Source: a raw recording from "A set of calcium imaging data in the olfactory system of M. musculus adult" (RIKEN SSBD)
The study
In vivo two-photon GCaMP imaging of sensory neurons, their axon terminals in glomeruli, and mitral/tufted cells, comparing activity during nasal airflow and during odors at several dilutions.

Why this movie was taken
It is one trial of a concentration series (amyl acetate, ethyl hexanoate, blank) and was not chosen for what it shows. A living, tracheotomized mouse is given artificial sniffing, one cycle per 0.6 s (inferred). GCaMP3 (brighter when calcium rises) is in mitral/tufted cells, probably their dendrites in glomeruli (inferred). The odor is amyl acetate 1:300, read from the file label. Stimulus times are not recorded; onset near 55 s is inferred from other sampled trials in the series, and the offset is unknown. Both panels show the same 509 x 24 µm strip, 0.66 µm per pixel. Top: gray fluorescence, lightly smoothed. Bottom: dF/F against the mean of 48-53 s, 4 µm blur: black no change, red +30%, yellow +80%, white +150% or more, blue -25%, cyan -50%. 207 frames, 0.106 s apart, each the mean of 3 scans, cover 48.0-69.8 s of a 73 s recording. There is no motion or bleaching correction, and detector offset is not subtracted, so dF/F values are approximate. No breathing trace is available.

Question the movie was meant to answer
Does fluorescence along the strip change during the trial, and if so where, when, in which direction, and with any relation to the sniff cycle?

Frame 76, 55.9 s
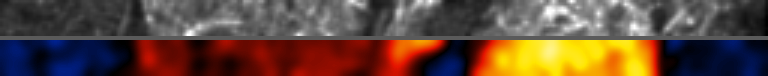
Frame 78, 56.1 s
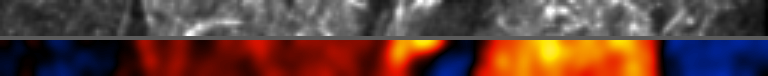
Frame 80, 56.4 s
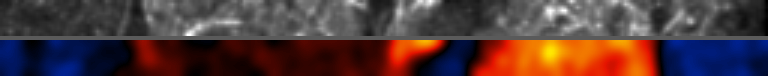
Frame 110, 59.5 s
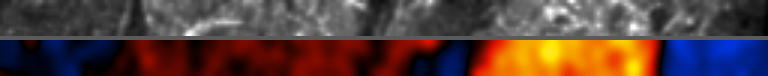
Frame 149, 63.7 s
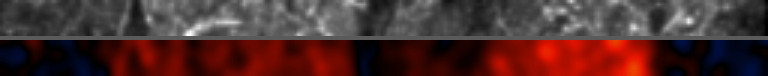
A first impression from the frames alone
Far-end suppression deepens while the neighbouring excitation declines, and outlasts it. Seen: the far end is about 10% below baseline at 56.1 s and sinks to about 25% below at 61.7 s. Over the same time the larger domain's peaks fall from about 77% to about 50%, then drop off. The far end is still low at 64.7-65.4 s and returns near baseline only by about 66.0-66.6 s. Established: GABAergic interneurons can suppress mitral/tufted glomeruli beside excited ones. Inference: suppression that simply tracked neighbouring excitation should weaken with it. A slow build-up over about 5 s and slow release suggest accumulating inhibition, adapting sensory input, odor blocking the receptors at the far end, or slow indicator equilibration from a high resting calcium.

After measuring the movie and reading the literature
Odor halves a sniff rhythm before glow sinks
In 3 of 3 amyl acetate trials in one mouse, one patch of smell-circuit tissue lost about half of its sniff-by-sniff calcium rhythm within about the first sniffs while its average signal sank over seconds, a pattern that a sudden loss of input read through a slow calcium signal is enough to produce.

What cannot be tested here comes first: there are no sensory-terminal images, no drug and no repeat at any dose, so the cause is open. Everything below concerns one domain in one mouse.

Before odor, the far end carries a calcium rhythm of about 20% locked to the 0.6 s sniff, in 5 of 5 trials. In amyl acetate 1:300 its cycle mean sinks from -8 to -20% between 55.5 and 61 s as the neighboring excitation falls from 64 to 39%. This deepening is seen in 3 of 3 amyl acetate trials and is absent from the blank and from ethyl hexanoate, although both share a dip of 5-7% at 55 s. Image shifts of at most 0.2 pixel do not explain it.

'Outlasts' is not confirmed. By half times the far end returns later than the neighbor decays in 2 of 3 trials, by about half a second; by 80% times in 0 of 3.

The rhythm adds something the first reader did not have. It drops to about half in the first two odor cycles and then stays nearly flat while the mean goes on sinking, in 3 of 3 trials and 18 of 18 sub-blocks that are not independent. In 1:2700 one measure falls slightly further. At offset it returns to 78-95% of baseline in the first two cycles, while the mean is still -8 to -13%. A step loss imposed on the blank resembles the data; a gradual loss does not.

I first read differing time constants between dilutions as evidence against a slow indicator. A noise test withdrew that: blank-like wobble alone spreads recovery estimates from 0.75 to 4 s. A single linear kernel with fast and slow parts, given a sudden halving of drive, reproduces the pattern qualitatively. So the slow sink needs neither accumulating inhibition nor separate control of tonic activity.

The neighbor could still contribute with a lag, since its filtered trace explains 85-94% of the mean, but a constant drive explains 97-98%, and at 1:2700 a weaker neighbor goes with a far end that is no shallower.

Odor suppression of mitral/tufted glomeruli is known; in the nearest paper opened, suppressed calcium usually came with suppressed glutamate (PMC8059884), which fits lost input. The split between rhythm and mean was not found in the passages read. The source paper could not be opened.

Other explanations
1. Lagged inhibition from the neighbor: about 15%. For: neighbor excitation low-passed at 1.5 s explains 85-94% of the mean. Against: a constant box drive explains 97-98%; at 1:2700 the neighbor is about a third weaker (35 versus 50% at 59 s) yet the far end is no shallower (-23 versus -18%), raising the needed gain from 0.40 to 0.54 (0.37 at 1:900); in ethyl hexanoate the neighbor is +27% at 65.3 s with the far end near baseline. Glomeruli outside the strip are untested.

2. Inhibition accumulating over seconds: about 10%. Against: the rhythm does not shrink in step with the mean. A slow tonic inhibition that spares the rhythm is not excluded.

3. Adapting sensory input: about 5%. Against: rhythm loss is early; it returns to 78, 83 and 95% of baseline in the first two-cycle window after 61.7 s.

4. Light from the neighbor masking an early drop: under 3%. Against: near and deep bands sink alike with a sharp border. The residual rhythm peaks away from the neighbor's (196 versus 237 ms late in 1:300).

5. Motion, focus, bleaching: under 2%; blank lacks the loss.

Airflow or valve change may cause the first 5-7% of the dip (blank and ethyl hexanoate share it), but not the later depth or the halved rhythm.

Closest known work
Nearest opened: PMC8059884 (passages): suppressive glutamate and calcium responses on M/T dendrites over several sniffs; suppressed calcium nearly always with suppressed glutamate. Same: odor suppression below baseline in M/T glomerular tufts. Differs: in the passages read, no separate time course for sniff-rhythm amplitude and mean level.

PMC11908152 (passages): suppressed M/T glomeruli across concentrations; amplitudes in 1.2 s windows, no rhythm analysis seen.
PMC6597857 (passages): inhalation-linked suppression visible only when ongoing activity is high; 0.25 Hz inhalation.
PMC7378796 (passages): sniff-locking and inhibitory odor responses; cites Iwata 2017; no slow mean against fast rhythm.
PMC7335155 (passages): sensory-neuron antagonism, inhibitory responses in glomeruli; no M/T kinetics.
PMC3610170 and PMC4219419 (passages): sniff-locked M/T glomeruli; slow modulation of mitral responses; no equivalent found.

Left as new: only the measured split between early rhythm loss and slow mean sink in one suppressed domain, which a slow calcium readout can produce.

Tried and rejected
Instantaneous neighbor tracking: R2 0.45-0.55, rejected. Dose-dependent time constants: rejected as evidence, because blank-like wobble gives the same spread. Subtracting the blank changes fitted sink constants from 2.0, 2.0, 1.5 to 4, 3, 3 s, so they are loose. Raw peak-to-trough hysteresis was replaced by detrended values. Slow gain as the cause of rhythm loss: rejected with synthetic traces. Light spill, motion, focus: checked. Suppression outlasting the neighbor: 2 of 3 by half times, 0 of 3 by 80% times. Failed runs: checks and part of 18, redone in 19 and 23.

Processing as a cause: frames average 3 scans (0.106 s), under a fifth of a 0.6 s sniff, which weakens the rhythm alike before and during odor; the 4 µm blur acts in space only. Neither makes a 5 s sink or an odor-timed halving. The dF/F scale and missing offset subtraction affect size, not time course. Only 48-69.8 s was available.

